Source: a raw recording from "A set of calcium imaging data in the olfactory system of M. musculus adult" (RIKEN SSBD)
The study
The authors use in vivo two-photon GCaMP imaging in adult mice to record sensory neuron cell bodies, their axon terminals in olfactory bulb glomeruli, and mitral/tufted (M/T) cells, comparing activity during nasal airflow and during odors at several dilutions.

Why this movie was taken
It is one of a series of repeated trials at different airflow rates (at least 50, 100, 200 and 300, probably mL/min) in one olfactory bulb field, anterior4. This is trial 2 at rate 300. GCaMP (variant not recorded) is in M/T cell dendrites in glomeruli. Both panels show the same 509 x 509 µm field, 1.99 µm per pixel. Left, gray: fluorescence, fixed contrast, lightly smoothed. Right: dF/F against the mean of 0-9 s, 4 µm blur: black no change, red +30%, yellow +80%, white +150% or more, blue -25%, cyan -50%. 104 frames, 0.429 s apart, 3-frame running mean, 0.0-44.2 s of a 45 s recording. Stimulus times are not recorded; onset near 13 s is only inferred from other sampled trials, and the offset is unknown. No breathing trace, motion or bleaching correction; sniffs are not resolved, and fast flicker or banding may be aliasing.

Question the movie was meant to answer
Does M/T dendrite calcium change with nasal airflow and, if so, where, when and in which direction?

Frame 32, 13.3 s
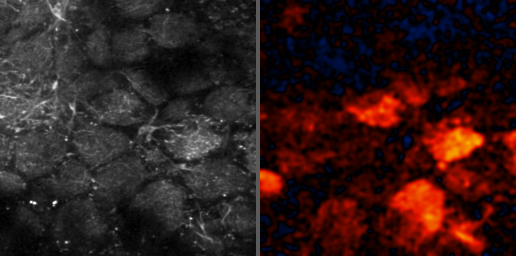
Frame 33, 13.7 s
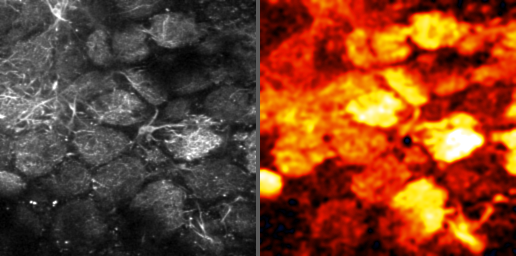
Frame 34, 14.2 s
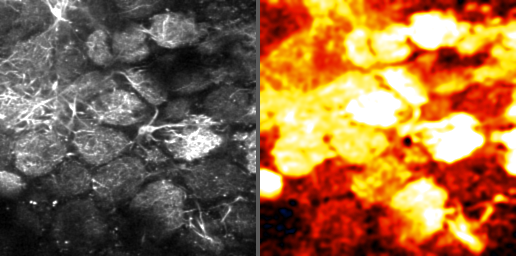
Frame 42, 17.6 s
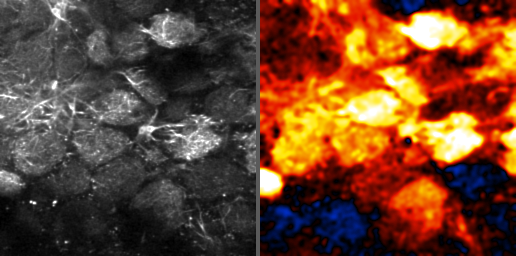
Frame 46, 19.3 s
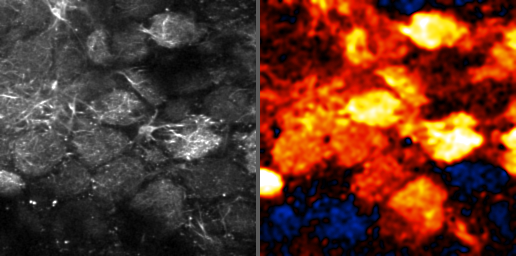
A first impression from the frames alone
Neighbouring glomeruli share suppression and aftermath but differ in early excitation. Seen: one bottom-left glomerulus is excited at 13.3-14.2 s, then falls below baseline by about 15.4 s. The corner one next to it dips without any visible excitation. Both later rise to about +15-20% and taper after 36 s. From the earlier trial comparison, not these frames: the corner dip lasts to about 24 s even at lower rates, where excitation elsewhere ends near 17 s, and the late rise repeats in all four 300 trials. Inference: a stimulus-locked reduction of tonic input or a separately driven inhibitory circuit may control both, with only one receiving early sensory excitation.

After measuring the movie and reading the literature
Airflow dims two glomeruli, which brighten afterwards
While air flowing through the nose excites most of the imaged mouse olfactory bulb, two small neighbouring patches of output-cell dendrites dim and then brighten when the response period ends, together at high flow but not at low flow; the cause was not tested.

Tests that could not be run come first: there are no stimulus times, breathing trace, sensory-axon signals or drugs here, so the cause of what follows is untested.

Nasal airflow excites most mitral/tufted dendrites in this field, yet two dim glomeruli at the bottom left lose calcium signal. In the main movie both sit about 19% below baseline (left panel) from 17 to 23 s, return through baseline at 24.9 s and overshoot to +36-49% by 28-31 s, roughly +15-17% in the right panel. After subtracting a local ring the dips remain at 12-16% and the rises at 17-39%.

The claimed early difference is less secure. The second glomerulus, B, brightens at onset, but so does its ring. Ring-subtracted, B exceeds noise clearly in only 1 of 6 movies, while the corner glomerulus, A, is already below its ring in 6 of 6. B is brighter than A at onset every time; that B is itself excited is not shown.

A's raw dip and late rise appear in 6 of 6 movies, with release between 24.0 and 25.3 s. The dip survives local subtraction in 5 of 6; at 50 the field and inert dots also dim, leaving a marginal 5-8%. On a blind grid of 400 patches, only patches at A show dip and rise in at least 5 movies. Image shift is at most 0.3 pixel and inert dots hold steady at 200-300. The running mean and display scaling cannot create a ten-second local dip, but amplitudes depend on them.

A and B match at high flow only. Their correlation is 0.96-0.98 in the four movies at 200 and 300, 0.77 at 100 and -0.16 at 50, where B has no late rise. One controller acting alike on both is therefore not enough.

Two causes are nearly tied. Airflow may withdraw a tonic drive to A (about 40%), since A does not recover at 50 while its excited neighbour fades. Or excited neighbours may inhibit it (about 38%): one about 80 um away stays strongly active to 24 s at 200-300, and the ring-subtracted dip weakens from 0.13-0.17 at 300 to 0.05-0.08 at 50. That last result counts against a rate-independent switch, which the raw traces had suggested.

The source paper could not be read; the record has no text. Clean-air suppression of mitral/tufted cells is published (PMC6597857), and airflow contributes to basal glomerular activity (PMC13116878). Iwata 2017 and Wu 2017 were unreadable and may report this. What is left is a repeated local example in one field: a new case of a known kind.

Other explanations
1. Interglomerular inhibition by excited neighbours, about 38%, nearly tied with my lean. For: left-edge glomerulus G, about 80 um from A, stays excited until about 24 s at 200-300 (+1.9 to +2.95 at 17-23 s); ring-subtracted dips in A weaken with rate and B's vanish at 100 and 50. Against: within the 50 trial G falls from +0.75 to +0.18 while A does not recover (raw -0.31/-0.32; ring-subtracted -0.05/-0.08). A source outside the plane is not excluded.
2. Both together (loss of drive in A, lateral inhibition in B), about 12%. Fits the A-B dissociation; untestable here.
3. Focus shift, blood absorption or scatter, about 8%. Against: shift at most 0.3 px in six movies, steady dots at 200-300, A-restricted shape, common timing. For: 50_1 dims widely and its dots dip; haemodynamics and z-motion were not measured. Scatter probably explains much of B's early peak.
4. Spontaneous drift, below 2%. Against: A below zero in 14/14 frames in all six movies.
5. Changed breathing during airflow: not separable, no breathing trace; it would act through any of 1 or 2 or my lean.

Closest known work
Nearest opened: PMC6597857 (passages): artificial inhalation, two-photon imaging; 21 of 231 superficial tufted and 2 of 89 mitral cells suppressed by clean-air inhalation alone. Same: air-only M/T suppression. Left as new: a sustained glomerular dip with a late rise, and two neighbours that match at high flow but part at low flow, none of which is in the passages read.
PMC13116878 (opened, passages): basal glomerular activity depends partly on airflow and slightly on ambient odour; cites Iwata 2017 for airflow responses in about 50% of glomeruli (sensory axons) and 80% (mitral dendrites). Differs: nostril plugging, no airflow-evoked suppression series.
PMC11908152 (opened, passages): suppressed and mixed M/T glomeruli in awake mice, suppression growing with excitation; cites Economo 2016 that total excitation poorly predicts suppression amount. Differs: odour, not airflow.
PMC12506969 (opened, passages): airflow discrimination and bulb inhibitory neurons; no M/T glomerular suppression in passages read.
PMC7335155 (opened, passages): odour-mixture antagonism; not airflow.
PMC3610170 (opened): none of the searched words (suppress, rebound, inhibitory, decrease in fluorescence) occurs.
PMC3027679 (abstract only): flow rate reshapes rat bulb odour responses.
PMC6596515, Wu 2017 on airflow-evoked bulb patterns: not in the open collection, unread, a likely place for prior reports.

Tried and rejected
Rejected or narrowed: (a) B's early excitation as secure: ring-subtracted it is +0.11 in 100_4 and -0.03 to +0.06 in the other five. (b) My earlier claim that A's dip does not depend on rate: raw values suggest it, ring-subtracted values do not. (c) One controller acting alike on A and B: contradicted by the 100 and 50 trials. (d) Excitation ending everywhere by 17 s at low rates: G still carries +0.77 at 20-23 s at 100 and +0.18 at 50. (e) In-plane motion: at most 0.3 px. (f) ROI choice: raw A values similar at radius 8, 11 and 13. (g) Zero clipping: negligible. (h) Suppressed glomerulus D (205,176) as support: its late rise is inconsistent (present in 300_2 and 200_1, absent in 300_1). Dark patches near (130,225) in the a check maps lie over dim tissue and were not interpreted.

